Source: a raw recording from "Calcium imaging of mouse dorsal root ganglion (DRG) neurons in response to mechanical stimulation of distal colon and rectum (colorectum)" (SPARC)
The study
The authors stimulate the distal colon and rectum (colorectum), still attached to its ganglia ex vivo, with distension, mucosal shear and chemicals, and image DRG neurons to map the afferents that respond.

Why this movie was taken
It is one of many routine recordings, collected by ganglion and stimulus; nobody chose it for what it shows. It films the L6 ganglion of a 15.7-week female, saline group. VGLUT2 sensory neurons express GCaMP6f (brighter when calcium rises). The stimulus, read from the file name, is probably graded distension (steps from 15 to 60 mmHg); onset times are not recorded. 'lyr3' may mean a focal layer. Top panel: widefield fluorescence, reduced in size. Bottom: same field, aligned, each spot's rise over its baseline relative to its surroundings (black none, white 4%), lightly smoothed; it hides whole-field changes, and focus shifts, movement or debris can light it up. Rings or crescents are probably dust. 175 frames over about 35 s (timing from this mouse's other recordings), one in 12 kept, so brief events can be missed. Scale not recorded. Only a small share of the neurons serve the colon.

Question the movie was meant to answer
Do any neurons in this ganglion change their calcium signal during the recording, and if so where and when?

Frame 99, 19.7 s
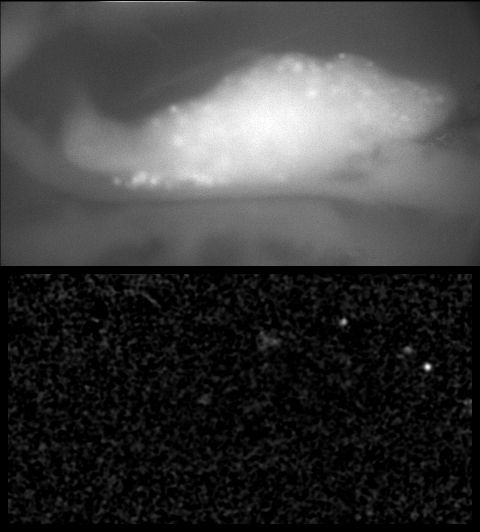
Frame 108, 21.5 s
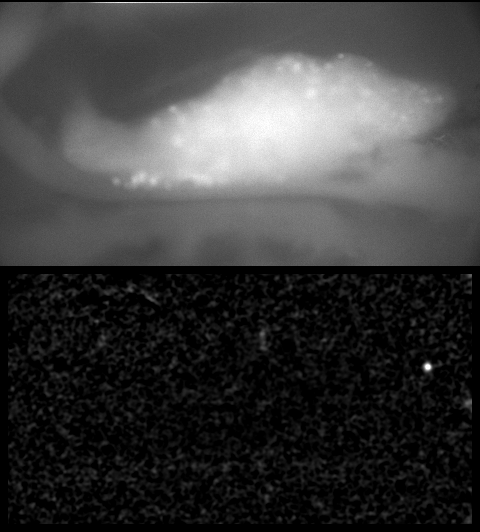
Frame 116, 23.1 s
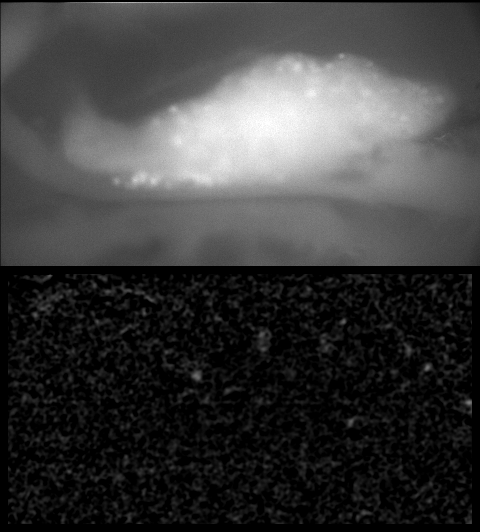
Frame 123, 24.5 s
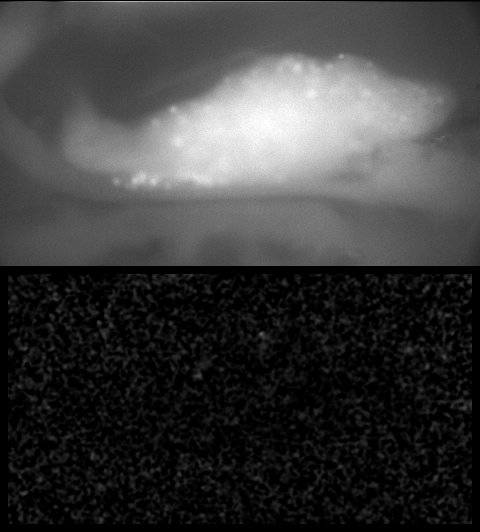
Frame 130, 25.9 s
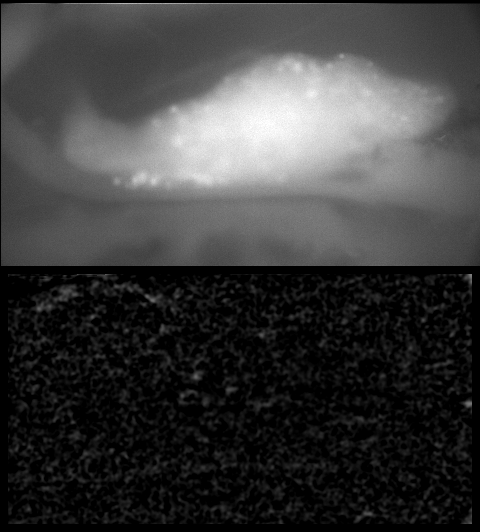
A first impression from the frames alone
One soma stays silent under the two weaker pulls and fires under the two stronger ones, as a high-threshold distension afferent would. Seen: the compact spot is absent through the first two pulls, appears at about 19.3-19.7 s with the third, returns at 27.4 s during the fourth and has cleared by about 34 s, always at one place. It stays bright at 31.0-31.4 s while the dust crescents and outside streak vanish, so misalignment cannot explain it. Known: high-threshold colorectal afferents respond only to strong distension. Inference: this cell is one of them. The onset lag is inconsistent, near zero at the third pull but 1.5 s or more at the fourth. The notes also report the same site active late in a shear recording, so spontaneous bursts remain possible.

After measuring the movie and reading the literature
A gut nerve cell usually favouring strong stretch
One nerve cell in a mouse ganglion stayed quiet during two weaker apparent stretches of the bowel and lit up during two stronger ones, but this exact pattern appeared in only one of four stretch recordings and the cell also fired late in a flow recording, so a fixed strong-stretch threshold is not established.

What could not be tested comes first: pressure was not logged, step order was not randomised, and no unstimulated recording was available. The evidence concerns one soma.

In this movie the observation holds. In raw fluorescence, relative to its surround, the soma is flat for 96 frames, rises from frame 97 to 8.4% at 106, and again from 137 to 9.2% at 150, clearing by about 170. The surround barely changes and the spot stays put, so displacement, smoothing or display scaling did not make it. Keeping one frame in 12 may hide brief spikes.

Tissue motion suggests four pulls of about 5 s, matching the published 15, 30, 45 and 60 mmHg protocol. The soma averages 0.2, 0.3, 4.0 and 4.3% across them; other ganglion points average zero. Coupling is less certain: shifting this trace gives p=0.057, the fourth pull's response lags about 1.5 s, and transients occur as pulls three and four end.

Exactly this pattern occurs in 1 of 4 distension movies. Pulls three and four are the largest in 3 of 4. The clearest repeat is lyr0_1, where the position predicted from the ganglion tip matches an active spot within about 2 px, with graded responses of 0.1, 1.8, 3.0 and 5.1%; it includes the second pull and a 2.8% rise after the last. Blurred lyr1_2 gives 0.7, 1.3, 2.7 and 3.3%, with gaps near 2%. Equally blurred lyr2_2 is reversed: 2.2, 1.7, 0.4 and 0.2%. The blurred pair shows no preference (p=0.22). Excluding the movie that suggested the idea, the remaining three give p=0.020, ranging from 0.014 to 0.048 with window choice.

In 1 of 2 shear movies, the same in-focus soma is silent for about 18 s of flow and then bursts to 12%. Pre-stimulus frames are quiet in 6 of 6 movies, but each covers only about 5 s and three are blurred.

High-threshold muscular afferents are a published class: they respond at 30, 45 and 60 mmHg only and form 18% of colorectal cells recorded in L6 in PMC6513768. The cell matches that rule in lyr0_1 and partly here. The shear burst and reversed run do not fit a stable member, though the blurred spot may be another cell. Contraction or spontaneous firing could explain part or all of it.

Conclusion: the transients are real and probably partly stretch-driven; a fixed high-threshold identity is unproven (30%). It is a new case of a known kind. A threshold that shifts between runs is only a possibility, needing logged, randomised pressures and repeats in one focal plane.

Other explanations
1. Spontaneous or contraction-driven bursting that overlaps steps by chance. For: late shear burst, reversed lyr2_2, 1.5 s lag at step 4, transients at frames 124 and 155-156, main p=0.057, and a rise to 2.8% after the last step in lyr0_1. In the shear movie the c1 site also rises near frames 115 and 130, as a shared bowel event might cause. Against: onset at step 3 within a frame, graded lyr0_1 response, no pre-stimulus events in 6 of 6 movies, leave-main-out p=0.020. About 30% as sole cause.
2. Stable high-threshold muscular afferent, the first reader's reading. The laboratory's rule is response only to 30, 45 and 60 mmHg. For: lyr0_1 fits it (1 of 4); main fits only with a threshold above step 2. Against: lyr2_2, weak step-1 signal in lyr1_2 (rank p=0.016), shear burst. About 30%.
3. Low-threshold or muscular-mucosal afferent with variable or fatiguing response. For: lyr2_2 steps 1-2, shear burst. Against: silent at step 1 in both in-focus distension movies; shear burst begins 18 s after flow onset. About 20%, overlapping 1.
4. The blurred lyr2_2 spot is another, deeper cell. For: half-max diameter 12-13 px against 7-8 px in focus. Against: lyr1_2 is equally blurred (12-13 px) at the same place within about 1 px, so both count or neither does. About 35%; removing both leaves 2 of 2 in-focus distension movies favouring steps 3-4.
5. Motion, focus, alignment or display processing. Against: raw trace, flat surround, fixed centroid, slow decay, persistence to frame 160 after displacement ended. Under 3%.

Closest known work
Nearest: PMC6513768 (opened). Same laboratory, method and mouse line; 791 colorectal afferents; 18.2% of L6 cells high-threshold muscular, clustered caudally; Fig. 3B caption shows graded-distension recordings. Same: an L6 soma preferring stronger distension. Left as new: only a possible change of pattern between runs in one cell, not secure. Which end of our ganglion is caudal is unknown.
PMC7991386 (opened): same protocol, four-class scheme and alignment. Differs: male mice, pooled counts.
PMC3995067 (not opened, abstract): gut nociceptor defined as a high-threshold afferent; concept only.
PMC13254814 (not opened, abstract): bladder afferents classed by physiological versus noxious distension; different organ.

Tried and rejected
Own sub-pixel re-registration gave jittery shifts, mostly under 1 px, up to 1.15 px in shear, probably pulled by fixed dust, so traces come from the deposited aligned frames. First guessed position in lyr0_1 was flat; the field had moved and a rotation-scale fit corrected it. Combined test including main (p=0.003) set aside as circular because main suggested the pattern; leave-main-out used instead. Aperture was widened to 5 px for the two blurred movies, a choice made after seeing the blur.
Projection, averaging, excerpting: not a projection. The lower panel is smoothed and background-relative, but the events are in the raw top-panel trace. One frame in 12 of 2100 is kept, so short spikes and exact lags can be missed; it cannot create rises lasting many frames, but 'silent' means no transient seen at 5 frames/s. Baseline subtraction can distort small slow values (1-2%), which matters for lyr1_2 and lyr2_2, not for the 8-9% events.
Positive control: the same trace method recovers c1 at frame 5 and c2 at frame 90. Searches for off-responses and variability found no direct match. lyr0_3 and other animals not opened (limit of five).

